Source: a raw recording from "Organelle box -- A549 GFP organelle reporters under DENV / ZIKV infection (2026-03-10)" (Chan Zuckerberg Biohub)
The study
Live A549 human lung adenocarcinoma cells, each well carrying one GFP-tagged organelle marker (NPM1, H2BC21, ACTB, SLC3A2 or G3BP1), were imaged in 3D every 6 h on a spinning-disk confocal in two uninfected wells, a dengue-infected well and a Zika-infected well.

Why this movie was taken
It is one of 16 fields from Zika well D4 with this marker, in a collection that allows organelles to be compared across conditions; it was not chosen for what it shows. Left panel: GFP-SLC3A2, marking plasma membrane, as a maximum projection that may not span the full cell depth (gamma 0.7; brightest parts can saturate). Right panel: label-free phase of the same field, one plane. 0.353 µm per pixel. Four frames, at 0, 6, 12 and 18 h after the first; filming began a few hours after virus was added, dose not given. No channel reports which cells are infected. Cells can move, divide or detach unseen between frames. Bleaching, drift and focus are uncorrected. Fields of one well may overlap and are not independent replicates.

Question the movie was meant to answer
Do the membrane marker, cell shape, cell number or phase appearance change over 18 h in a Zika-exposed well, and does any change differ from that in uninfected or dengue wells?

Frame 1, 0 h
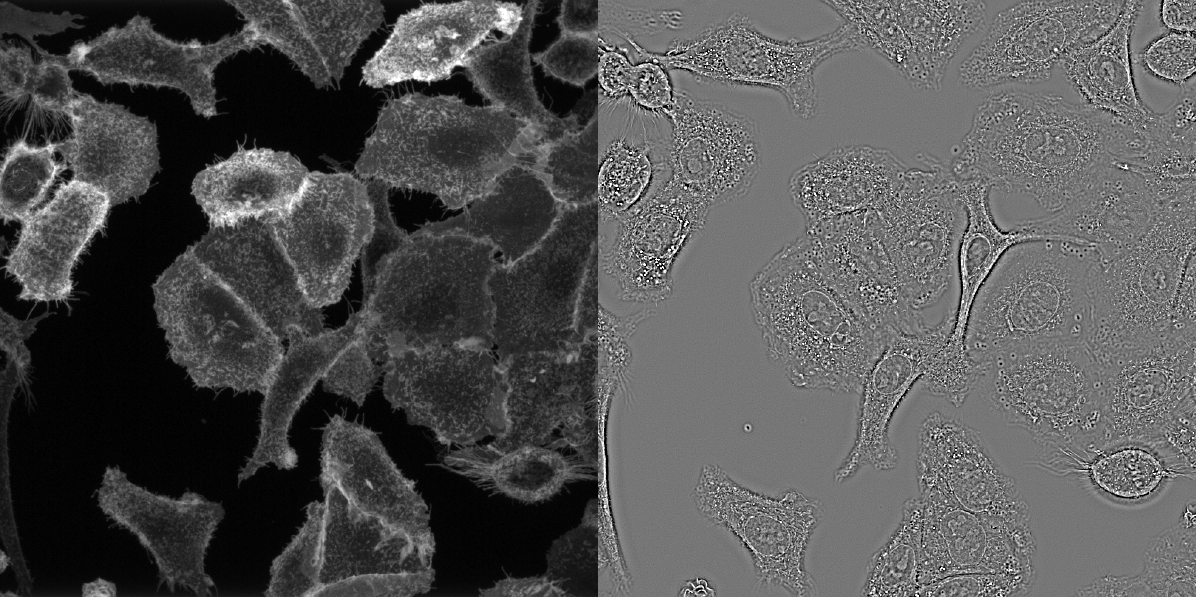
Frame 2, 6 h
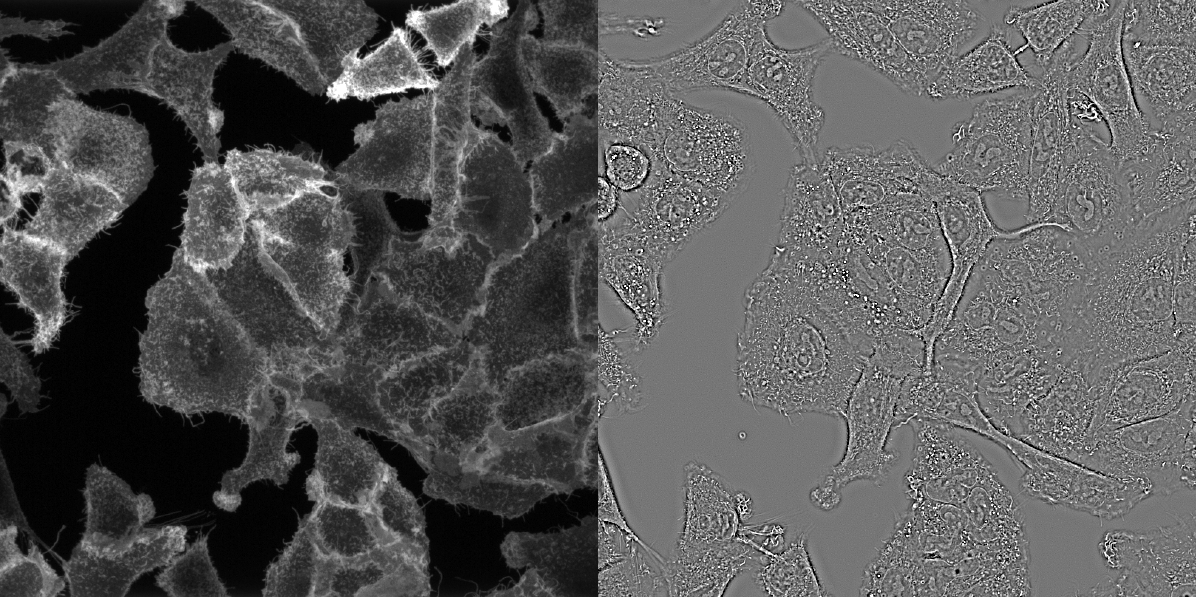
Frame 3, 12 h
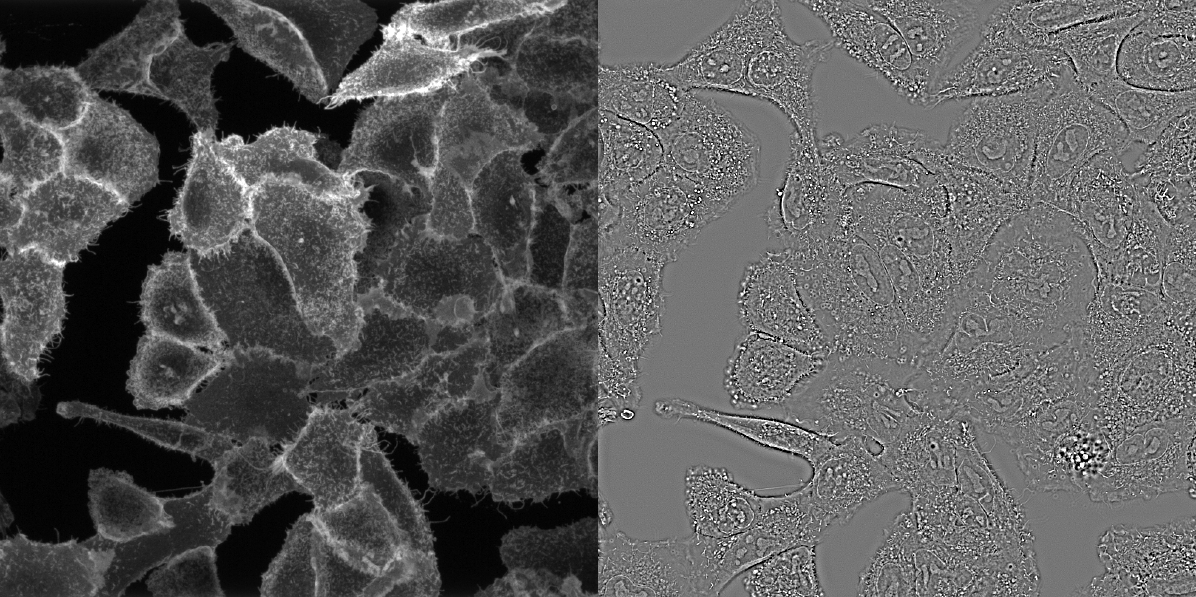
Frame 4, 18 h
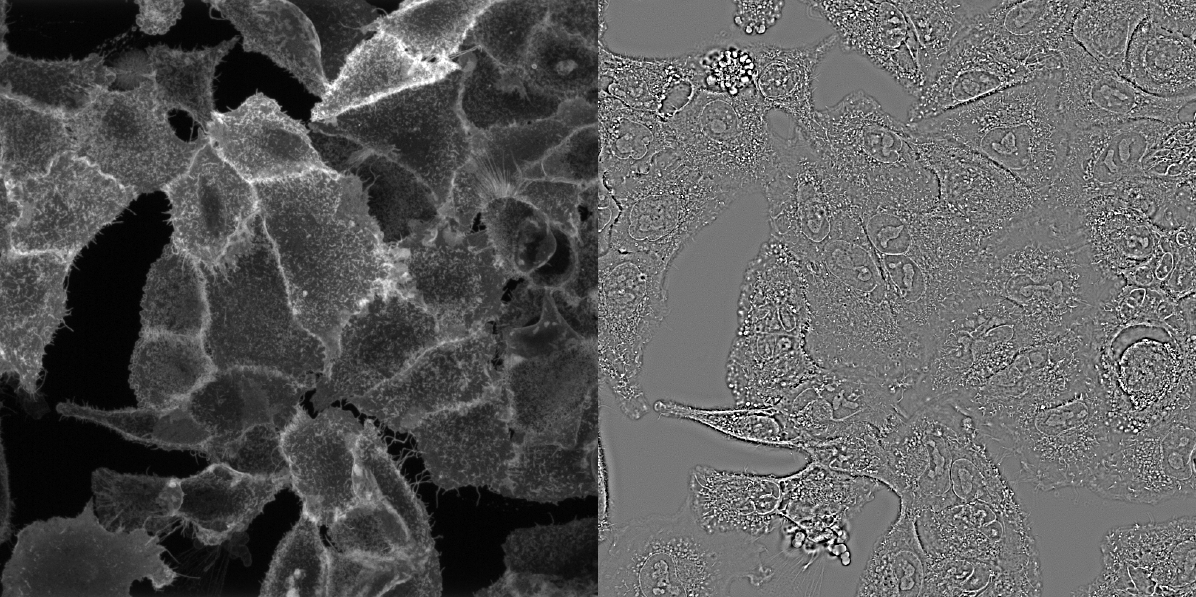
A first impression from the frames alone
Many nuclei become indented, kidney-shaped or lobed by 18 h, at least one around a granular body beside the nucleus. Seen: deeply indented or lobed nuclei go from 0 of 19 at 0 h to 15 of 42 at 18 h by eye, and in the clearest cell a rounded granular body sits in the concavity. Known from other work: Zika gathers remodelled ER beside the nucleus and can bend it. Inference: some cells may hold such a compartment. The earlier counts, 7 of 28 in the dengue field, 3 of 22 in the other Zika field and 2 of 62 in sparser uninfected fields, suggest a flavivirus or density effect rather than a Zika-specific one.

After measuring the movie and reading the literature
Dented nuclei in Zika and dengue wells
At 18 hours 25 of 98 readable nuclei in two Zika-well fields and one dengue-well field were strongly dented or lobed, 14 of them around a grainy body, against 3 of 63 and none in three uninfected fields; which cells are infected, what the grainy body is and why the nuclei bend were not tested.

First, what could not be tested. No channel shows infection, ER or DNA, there is one well per virus, and close-ups over time could not be displayed. Cause is therefore inference.

In this Zika-exposed A549 field many nuclei that begin as smooth ovals are notched, cleft or lobed by 18 h. I scored shuffled, rotated tiles from six movies. Strongly deformed nuclei were 12 of 40 here at 18 h and 0 of 22 at 0 h; a second Zika field gave 5 of 28 and a dengue field 8 of 30. Three uninfected fields from two wells gave 1 of 23, 0 of 23 and 2 of 17. The first reader's observation holds.

In 14 of the 25 deformed nuclei in virus wells a granular, organelle-rich body fills the concavity; none of 63 nuclei in uninfected fields had one. Two dengue cells had it by 6 h. But the second Zika field had it in only 1 of 28, so for Zika this feature comes almost wholly from the movie in which it was noticed.

Crowding was the main alternative, because the virus fields are fuller. Tiles with 70-97% cover still differ, 16 of 49 against 0 of 40, though these bins were chosen afterwards and omit all three deformed uninfected nuclei. The Zika field at 0 h, as covered as two uninfected fields at 18 h, had none of 22. Density alone is unlikely, not excluded. The virus fields are also sharper, which could inflate the difference, and phase is a single plane of a reconstructed volume: an overlapping or tilted nucleus can look dented and a real dent can be missed. The GFP maximum projection was not used for scoring, so projection did not produce the result; six-hour gaps hide how dents form. With three fields a side the smallest exact two-sided p is 0.1, and my blinding was partial.

The best reading is that virus-remodelled ER gathers beside the nucleus and the nucleus bends round it. In A549 cells Zika replication complexes are known to collect on one side of the nucleus at the microtubule-organising centre, and Zika ER clusters merge into large perinuclear compartments. I found no measure of nuclear bending in the passages read. Eleven of 25 deformed nuclei lack a body, and some look like products of faulty division.

No paper comes with the data. I file this as a new, label-free case of a known kind. The decisive test is viral antigen or dsRNA with ER and lamin staining in the same cells, plus outlines from all H2BC21 fields.

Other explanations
1. Mitotic error, multinucleation or micronuclei, perhaps virus-driven. For: fragmented, trinucleate or vesicle-ringed nuclei without a body, mainly ZIKV_4, and 11 of 25 deformed nuclei without a body. Against: 14 of 25 do have one. Sole cause 0.15; contributor 0.6.
2. Crowding. For: virus fields are fuller at 18 h, 0.85-0.90 vs 0.61-0.75 cover; high-cover uninfected nuclei are almost absent (2 above 97%). Against: 16/49 vs 0/40 in shared bins (post hoc), 0/22 at 0 h at cover 0.75, and virus-well frequency does not rise with cover (16/49 at 70-97%, 9/49 above 97%). Cover is not nuclear packing. 0.15.
3. Well effect unrelated to virus (plating, handling, light). For: C4 and D4 are single wells. Against: both virus wells differ in the same direction from both uninfected wells. Not excluded, 0.15.
4. Focus or reconstruction. For: virus fields are sharper, and phase is one plane of a reconstructed volume. Against: smooth and dented nuclei lie side by side in the same frame. As sole cause 0.05; may inflate the difference.
5. Vacuole or engulfed cell pressing on the nucleus: a few cells only, such as the crescent vacuole at the right of frame 4.

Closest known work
Nearest opened: PMC13288479 (keyword passages). WNV and Zika in A549 and neural progenitors: replication vesicles and modified ER cluster on one side of the nucleus at the MTOC within a vimentin cage; WNV by 24 hpi in most infected A549 cells, and co-localised with HDAC6 by 30 hpi in WNV and Zika. Same: cell line, Zika, one-sided geometry. Differs: fixed immunostaining; no nuclear-shape measure and no dengue in the passages read. Left as new: counts of nuclear denting in unlabelled live cells, in dengue as well as Zika wells.
PMC10754076 (opened): Zika ER clusters merge into perinuclear main replication compartments of 50-300 square micrometres, live; no nuclear shape in passages read.
PMC10766649 (opened): SUN2 needed for flavivirus replication and cytoskeletal rearrangement; no nuclear deformation in passages read.
PMC8699624 (opened): Zika viroplasm organised by microtubules and MTOCs; keyword search for nuclear shape gave no match.
PMC13517270 (opened): Zika NS3 builds a replication-compartment-like structure; no match on nuclear shape in the text.
PMC3447744 (search abstract only): cytomegalovirus gives a kidney-shaped nucleus round a juxtanuclear assembly compartment; same geometry, unrelated virus.
PMC5303270, PMC5180086 (search abstracts only): Zika causes spindle and mitotic abnormalities, the basis of rival 1.

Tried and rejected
Density as the full explanation: made less likely, not excluded. Zika-specific effect: no support, Zika 17/68 vs dengue 8/30, p = 1.0. Repeated fields: phase cross-correlation among the six opened movies at 0 h gave peaks of 7.5-11.4 SD with no outlier, but no positive control was run. Second shuffled set left at 12 of 36 tiles because pictures ran out; close-ups asked for in checks were not shown, so no cell was followed through body formation. Envelope segmentation and solidity were not attempted.

